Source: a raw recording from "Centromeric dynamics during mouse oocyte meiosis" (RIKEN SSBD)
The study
A collection of confocal time-lapses of mouse oocytes on SUMO, PIAS ligases, Sgo2 and PP2A at centromeres, and on centromeric cohesion. As general background, PP2A-B56 is a phosphatase that shugoshin proteins such as Sgo2 can recruit to protect centromeric cohesion in meiosis.

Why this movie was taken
It is one of several similar recordings of oocytes expressing PP2A-B56-mNeonGreen (green), with H2B-mCherry marking chromosomes (magenta), apparently to follow the phosphatase over time. The file name suggests Figure S2B; no treatment is stated, and the B56 isoform is not given. One panel, a 30 µm field (0.068 µm per pixel), which covers only part of an oocyte. Each frame is a maximum projection of 10 planes 2.7 µm apart, so depth is lost. There are 234 frames about 4.3 min apart, 0 to 1002 min; time zero is the start of the file, and the meiotic stage there is not recorded. Three frames are missing and black. Whole-field jumps are probably re-centring. Images are smoothed, gamma 0.8, with one fixed contrast per channel; bleaching is uncorrected, so green may be mostly background and dimming need not be biological. There is no separate centromere marker.

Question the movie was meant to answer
Where is PP2A-B56 relative to the chromosomes, and does its distribution change during the recording?

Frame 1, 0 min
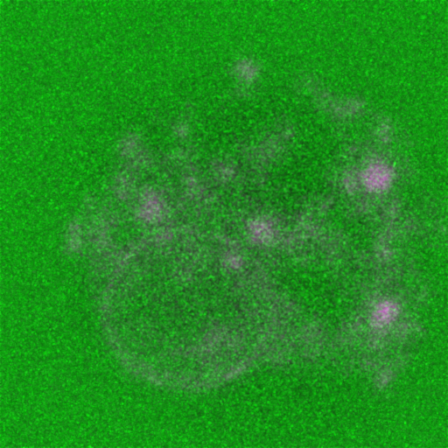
The oocyte is still in prophase I arrest: its nucleus, the germinal vesicle, appears intact, and PP2A-B56 is mostly outside it. H2B-mCherry shows uncondensed chromatin spread through a region about 24 µm across, within which the PP2A-B56-mNeonGreen signal is somewhat weaker than in the surrounding cytoplasm. That difference suggests a nuclear envelope limiting the phosphatase's entry, although cytoplasm above and below the nucleus, merged by the projection, could account for some of the signal inside. The brightest H2B clumps are probably chromocenters, where pericentromeric heterochromatin of several chromosomes clusters. A thin chromatin arc outlines a rounded body roughly 11 µm wide, most likely the nucleolus. PP2A-B56 forms no clear foci on any of these.

In mouse oocytes generally, resumption of meiosis breaks down the envelope, chromosomes condense into bivalents, and a spindle assembles to separate homologs. Separase then cuts cohesin along the arms, while shugoshin-recruited PP2A keeps centromeric Rec8 dephosphorylated and resistant to cleavage, holding sister chromatids together until meiosis II. PP2A-B56 also counters kinases at kinetochores, helping stabilise microtubule attachment.

The recording therefore tests whether the phosphatase gains access to the chromosomes, and whether it concentrates on part of them, if this oocyte resumes meiosis.

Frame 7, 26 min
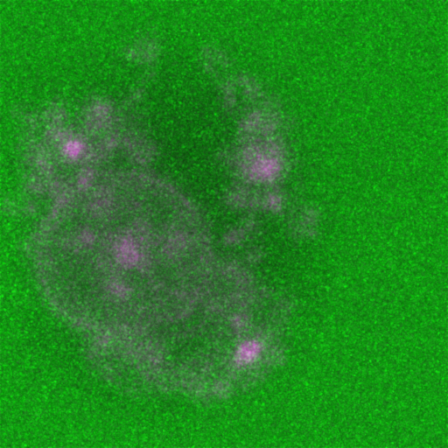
The oocyte is still holding PP2A-B56 out of its nucleus, so the envelope has probably not broken down. The nuclear interior is now clearly dimmer than the cytoplasm, most obviously in a pocket between the chromatin masses, which supports the earlier reading of a barrier. Most of that contrast appeared by 4 min, so better-centred optical sections are more likely than rapid export.

The nucleus keeps its chromatin architecture until about 17 min, then appears to turn. The chromocenter at one side rises while the opposite one descends, and the central one comes to overlie the presumed nucleolus as the chromatin outline narrows to about 20 µm. This coordinated shift suggests rotation, by the nucleus itself or by the whole oocyte rolling; nuclear deformation could also contribute. In mouse oocytes generally, cytoplasmic actin and microtubules can agitate the nucleus.

The chromatin remains diffuse, without individual bivalents, and PP2A-B56 forms no distinct foci on the chromocenters.

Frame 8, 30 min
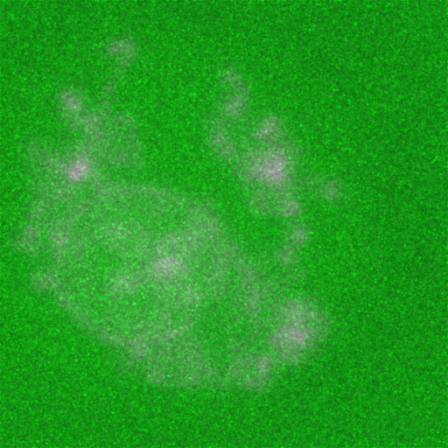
The oocyte has probably undergone nuclear envelope breakdown and resumed meiosis. Within one 4-minute interval, PP2A-B56-mNeonGreen fills the formerly dim nuclear interior: the pocket between chromatin masses goes from about 30% dimmer than the surrounding cytoplasm to about 10% brighter, and the region of the presumed nucleolus is brighter still. This supports the earlier reading of a barrier. Such rapid, whole-nucleus entry fits loss of envelope integrity better than gradual import; a focal shift is less likely because the chromatin is still in view and keeps much the same layout. The slight excess suggests the phosphatase is doing more than evening out, perhaps because the nuclear space lacks the organelles that take up room in the cytoplasm. In mouse oocytes generally, rising Cdk1 activity drives breakdown by dismantling lamina and nuclear pores.

The chromatin has not yet resolved into bivalents, although its outer masses look somewhat clumpier. The H2B-marked chromocenters shift unequally, the central and far-side ones by about 3 µm and another by little, so the nucleus is no longer simply turning and may be deforming.

PP2A-B56 now has access to the chromosomes, but it forms no distinct foci, so access precedes any visible centromeric recruitment.

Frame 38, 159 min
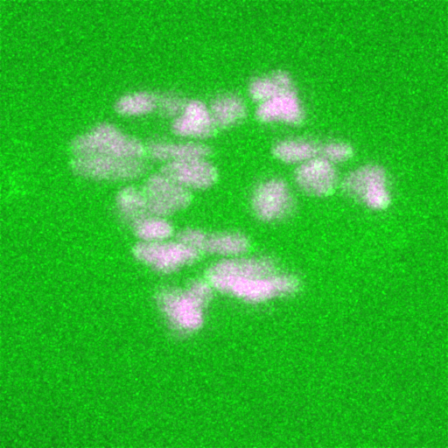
The oocyte has entered prometaphase I, and PP2A-B56 has first flooded the former nuclear space, then settled at discrete sites on the chromosomes. At 34 min the phosphatase fills a sharply rounded, nucleus-sized region about 23 µm across and about 1.5 times as bright as the cytoplasm. The excess drops to about 1.2 times by 39 min and about 1.1 by 52 min. This overshoot strengthens the reading of envelope breakdown. It probably reflects soluble protein entering organelle-free space, as described for other soluble proteins in C. elegans oocytes [PMC11222656], though transient binding there is possible.

The presumed nucleolus shrinks by 34 min and is gone by 39 min, while chromatin gathers to about 14 µm across by 52 min. The mass loosens from about 73 min into separate bodies, probably bivalents, spread over about 22 µm by 116 min. By 138-159 min several are elongated along a similar axis, without a metaphase plate. Growing spindle microtubules are probably spreading the bivalents, then pulling homologous centromeres apart.

Small PP2A-B56 foci emerge on the bivalents around 100 min and number about 15 by 112 min, later often at tips. Mouse centromeres lie near chromosome ends, so this fits centromere or kinetochore recruitment, without distinguishing cohesion protection from attachment control. Recruitment becomes visible over an hour after access. A PP2A-B56 patch lies beyond one end of the chromosome group from about 116 min, and by 159 min a fainter one lies beyond the opposite end; both could be spindle poles.

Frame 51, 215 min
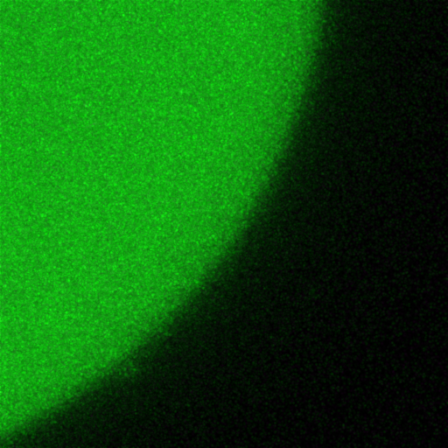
The oocyte is building a bipolar prometaphase I spindle, and PP2A-B56 is visible both on chromosomes and near probable poles. By 168-176 min many bivalents lie stretched and parallel, with about 20 PP2A-B56 foci, several at tips. This fits homologous centromeres being pulled toward opposite poles while chiasmata resist.

The fainter of the two phosphatase patches noted earlier becomes distinct by about 172 min and arc-like by 198 min, while its counterpart passes out of view after about 168 min. The two lay beyond opposite ends of the bivalents, near their shared axis, strengthening the spindle-pole reading. In mouse oocytes, many acentriolar microtubule-organising centres gather into poles; PP2A-B56 may associate with them here, though there is no pole marker.

Alignment is incomplete: at 198 min one rounded bivalent sits apart on the pole side, and there is no clear metaphase plate.

Most chromosomes leave view between 198 and 202 min, but that outlying bivalent, with a bright PP2A-B56 focus, and the polar arc remain until 206 min. By 211 min only cytoplasm and the oocyte margin are left. The bivalent and arc shift about 8 µm together in one 4-minute interval, and the margin shifts about 12 µm between 211 and 215 min, too fast for typical spindle migration, so oocyte or field movement is more likely. PP2A-B56's absence from foci now says nothing about its release.

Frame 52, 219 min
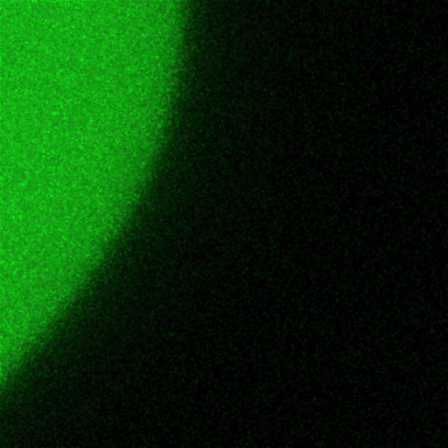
The oocyte as a whole has shifted about 9 µm further relative to the field in one 4-minute interval, so its meiotic state cannot be read here. Its margin keeps nearly the same smooth curvature and matches a simple translation of its earlier outline. That argues against cortical contraction, polar body formation or shrinkage, which would change the shape of the edge, and it strengthens the earlier reading of oocyte or field movement over spindle migration.

PP2A-B56-mNeonGreen remains evenly spread through the visible cytoplasm at similar brightness up to the margin, without cortical enrichment or distinct foci. This probably reflects a large soluble pool plus background, from which chromosomes could recruit only a small fraction.

No H2B-marked chromosomes are in view, so prometaphase I is presumably continuing elsewhere in the cell, but neither alignment nor PP2A-B56 at bivalent tips can be assessed until they return.

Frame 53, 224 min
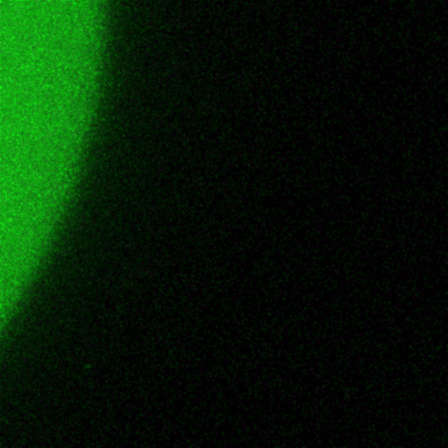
The oocyte keeps moving out of the recorded region as an intact cell, so its spindle and chromosomes still cannot be assessed. Its margin has retreated about 5 µm further in this 4-minute interval, less than the 9 µm of the previous one. The visible arc keeps its curvature and overlies its earlier outline after a simple shift, so whole-cell drift or field movement still fits better than cortical contraction or shrinkage. Slowing could mean the oocyte is settling, but two steps are too few to tell.

PP2A-B56-mNeonGreen stays evenly distributed and about as bright in the remaining cytoplasm, with no cortical enrichment. This is consistent with a stable soluble pool, although background contributes an unknown share.

No H2B-marked chromosomes are visible. Prometaphase I probably continues out of view, but this frame cannot show whether PP2A-B56 remains at bivalent tips or the probable spindle pole.

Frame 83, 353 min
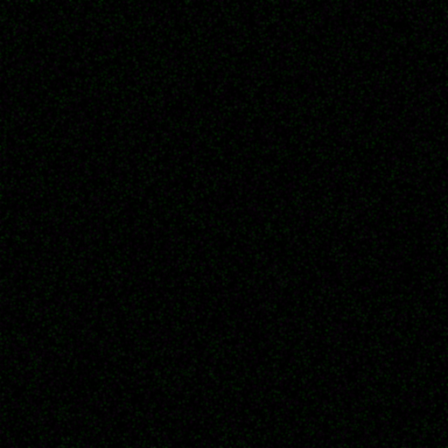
The oocyte has left the recorded region entirely, so this interval shows nothing of its meiosis. Its last visible strip, about 7 µm wide at 224 min, is already gone by 228 min, when only a faint haze remains along the side where it left, and neither PP2A-B56-mNeonGreen nor H2B-mCherry returns through 353 min. To vanish in one interval the cell must have moved at least 7 µm more, so it was not coming to rest. This continues the earlier retreat and makes departure more likely than lysis or loss of the phosphatase.

The near-dark field outside the cell shows that most of the earlier cytoplasmic signal came from the oocyte itself, which weakens the idea that it was mainly instrument background. Autofluorescence could still contribute.

By 353 min, envelope breakdown is about 5.4 h past. Mouse oocytes at this stage are generally aligning bivalents and often moving the spindle toward the cortex, usually before anaphase I. Whether this oocyte did so, or kept PP2A-B56 at its bivalent tips, is unknown.

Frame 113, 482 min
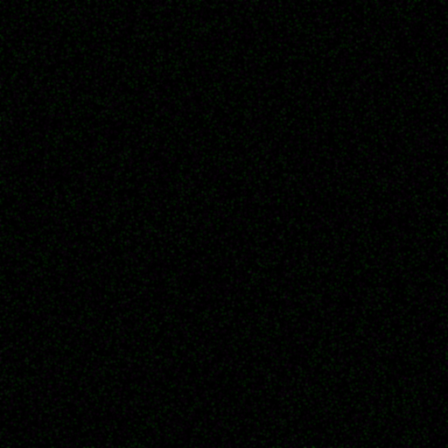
The oocyte stays outside the recorded region from 353 to 482 min, so its meiosis goes unobserved: no cytoplasmic PP2A-B56-mNeonGreen, H2B-marked chromosome or cell margin returns, only faint noise without structure. This absence reports the cell's position and says nothing about whether it survived, or whether the phosphatase was lost or released from bivalent tips.

The gap now covers an important period. By 482 min, envelope breakdown is about 7.5 h past. Three oocytes in companion recordings from the same set separated their homologs about 6-7 h after breakdown, so at that pace this one would already have passed anaphase I, although timing varies between oocytes. Once the spindle checkpoint is satisfied, APC/C activation frees separase to cut arm cohesin, while PP2A-B56 is expected to protect centromeric Rec8. Whether this oocyte reached that point is unknown. If it returns, paired bivalents or separated homologs would show whether anaphase I happened out of view.

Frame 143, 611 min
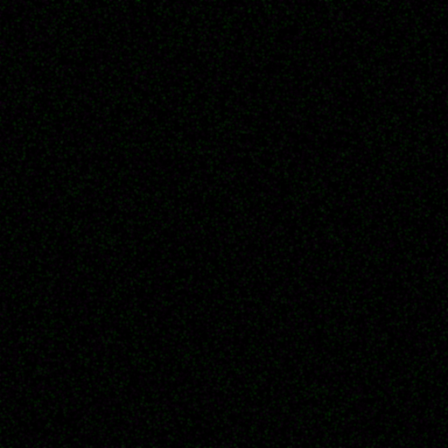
The oocyte remains outside the recorded region from 482 to 611 min, so its meiosis is still unobserved. No cytoplasmic PP2A-B56-mNeonGreen, H2B-marked chromosome or cell margin returns in the sampled frames. A few isolated points, such as those at 589 min, appear in one frame only and have no chromatin beside them, so they are probably detector noise or debris rather than PP2A-B56 at centromeres.

The gap now probably spans the stage most relevant to cohesion protection. By 611 min, envelope breakdown is about 9.7 h past, when many cultured mouse oocytes have separated homologs and extruded a polar body, or are about to. Whether this oocyte did so, or arrested in meiosis I, is unknown. The movie therefore supports PP2A-B56 recruitment to probable bivalent tips in prometaphase I, but cannot show whether it persists there through anaphase I.

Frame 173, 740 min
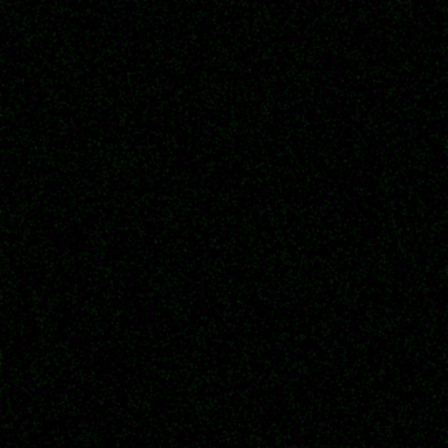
The oocyte is still outside the recorded region from 611 to 740 min, and the sampled frames show only structureless noise: no PP2A-B56-mNeonGreen cytoplasm, H2B-marked chromosome or cell margin. No polar body appears here either, but with the cell elsewhere that is no evidence that division failed.

Envelope breakdown is now about 11.8 h past. By then, most mouse oocytes that complete meiosis I in culture have extruded a polar body and are in, or approaching, metaphase II arrest, with sister chromatids held together only near their centromeres by the Rec8 that PP2A helped protect. If this oocyte has kept that pace, a return to view would probably show paired sisters rather than bivalents. PP2A-B56 foci could then be compared with those of prometaphase I, but the moment of homolog separation would already have been missed.

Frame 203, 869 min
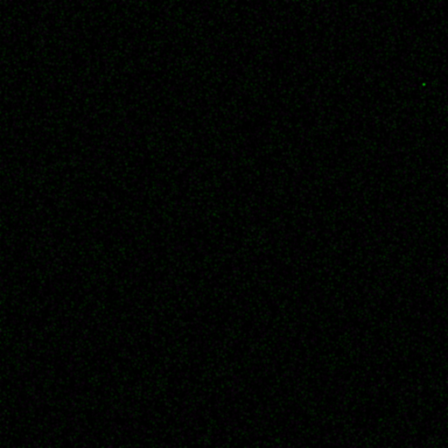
The oocyte remains outside the recorded region from 740 to 869 min, so its meiosis is still unobserved: no PP2A-B56-mNeonGreen cytoplasm, H2B-marked chromosome or cell margin returns in the sampled frames. A single bright point at 869 min has no chromatin or cytoplasm around it and is absent at 847 min, so it is probably detector noise or debris rather than PP2A-B56 at a centromere.

Envelope breakdown is now about 14 h past. By then, mouse oocytes that finish meiosis I in culture are generally held in metaphase II, where cytostatic factor (Emi2) restrains APC/C and the remaining centromeric cohesin keeps sister chromatids paired. Whether this oocyte reached that arrest is unknown. Its absence cannot test whether PP2A-B56 protected cohesion, so the movie's evidence for recruitment to probable bivalent tips still ends in prometaphase I, with many bivalents in view at 198 min and a single one at 206 min.

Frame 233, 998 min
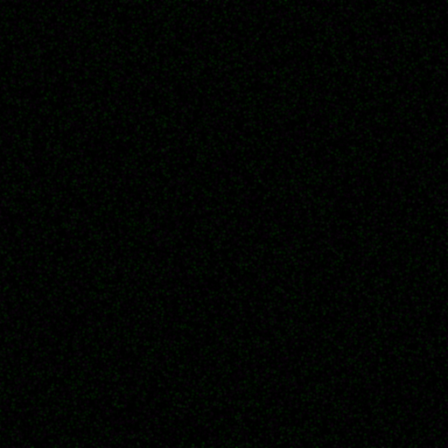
The oocyte never returns to the recorded region between 869 and 998 min, so essentially the end of the recording passes, about 16 h after envelope breakdown, with its meiosis unobserved. The sampled frames contain no PP2A-B56-mNeonGreen cytoplasm, H2B-marked chromosome or cell margin. Isolated points at 912 min are gone by 933 min and have no chromatin beside them, so they are probably noise or debris.

The movie therefore answers its question only for early meiosis I. PP2A-B56 is largely kept out of the prophase nucleus, enters at probable envelope breakdown, briefly exceeds the cytoplasm in the former nuclear space, and over an hour after entry concentrates at probable bivalent tips, with patches near likely spindle poles at opposite ends. Since the phosphatase was abundant around the chromosomes long before foci appeared, recruitment seems to need more than access, perhaps the build-up or modification of a receptor such as Sgo2, which is not imaged here. Persistence through anaphase I, and any role in protecting cohesion, remain untested in this oocyte.

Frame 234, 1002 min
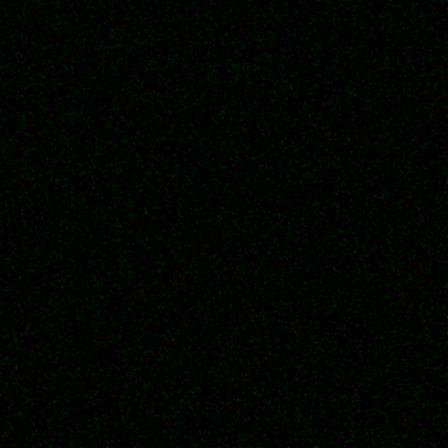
The oocyte is still outside the recorded region in the movie's last frame, so its final meiotic state is unknown. Between 998 and 1002 min only faint, structureless noise is present, with no PP2A-B56-mNeonGreen cytoplasm, H2B-marked chromosome or cell margin, and the speckle differs between the two frames as random noise would.

Nothing here changes the earlier conclusion. PP2A-B56 recruitment to probable bivalent tips is supported in prometaphase I, on many bivalents up to 198 min and on one still in view at 206 min, and whether homologs later separated, or sister centromeres stayed joined, cannot be judged from this oocyte. Even the recruitment seen does not show what the phosphatase does there, since Rec8 protection and kinetochore attachment control would both place it near centromeres. Separating them would need a centromere marker, and a similar recording that keeps the chromosomes in view through anaphase I would show whether PP2A-B56 persists there.

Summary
The oocyte resumed meiosis and reached prometaphase I before leaving view. At 0-26 min its nucleus held uncondensed, H2B-marked chromatin and largely excluded PP2A-B56. Between 26 and 30 min the phosphatase filled the nuclear interior, so the envelope had probably broken down, and at 34 min the former nuclear space was about 1.5 times as bright as the cytoplasm before the excess faded. In mouse oocytes generally, Cdk1 drives breakdown and chromosome condensation. The presumed nucleolus was gone by 39 min; chromatin gathered into a compact mass by 52 min, then opened by 95-116 min into separate bodies, probably bivalents. From about 138 min many lay stretched and roughly parallel, as expected if spindle microtubules pull homologous centromeres apart while chiasmata resist. PP2A-B56 foci emerged on the bivalents from about 100 min, later often at tips, where mouse centromeres lie. Patches near probable spindle poles appeared beyond one end of the chromosomes by 116 min and the other by 159 min. No clear metaphase plate had formed by 198 min. The oocyte then moved away: chromosomes were last seen at 206 min and cytoplasm at 224 min, and the cell was gone by 228 min. Anaphase I, when PP2A is expected to protect centromeric Rec8, was not seen.

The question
The movie answers partly. PP2A-B56 distribution does change: it is mostly cytoplasmic and weaker in the nucleus (0-26 min), enters the nuclear space without foci (30 min), is briefly concentrated there (34-47 min), then forms small foci on probable bivalents (about 100-206 min, clearest from 138 min). The 159 min frame shows foci at several bivalent edges and tips, above a large diffuse pool. Their position fits centromeres or kinetochores, but without a centromere marker, and with depth merged by projection, this remains an inference. The frames from 228 to 1002 min contain no cell, so they cannot show whether recruitment persists through anaphase I. Cohesion protection is untested.

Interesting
1. PP2A-B56 gained chromosome access around 30 min, but foci became visible only around 100 min. Recruitment may await a receptor's accumulation or phosphorylation; in mouse oocytes, Sgo2 localisation needs Bub1 and Mps1 kinase activity [PMC5612927]. The delay in visibility is fairly sure; its cause is not, since the compact chromatin and diffuse pool could hide weak foci. Imaging with tagged Sgo2 and a centromere marker, with and without kinase inhibitors, would test this.

2. PP2A-B56 patches beyond opposite ends of the bivalents, one becoming arc-like at 198-206 min, may mark microtubule-organising centres, perhaps regulating pole assembly. Their presence is fairly sure, their identity moderate; similar patches beside the spindle in a companion oocyte make a chance aggregate less likely. Co-imaging pericentrin and microtubules, then depolymerising microtubules, would test it.

3. PP2A-B56 overshot the cytoplasmic level in the former nuclear space at 34 min and fell most of the way back by 52 min. The event is sure, and two companion oocytes show it too; its cause is a guess. In C. elegans oocytes, soluble proteins also concentrate there at breakdown, probably because organelles are excluded [PMC11222656], but brief binding to nuclear material is possible. An inert fluorescent protein of similar size and an organelle marker would distinguish these.

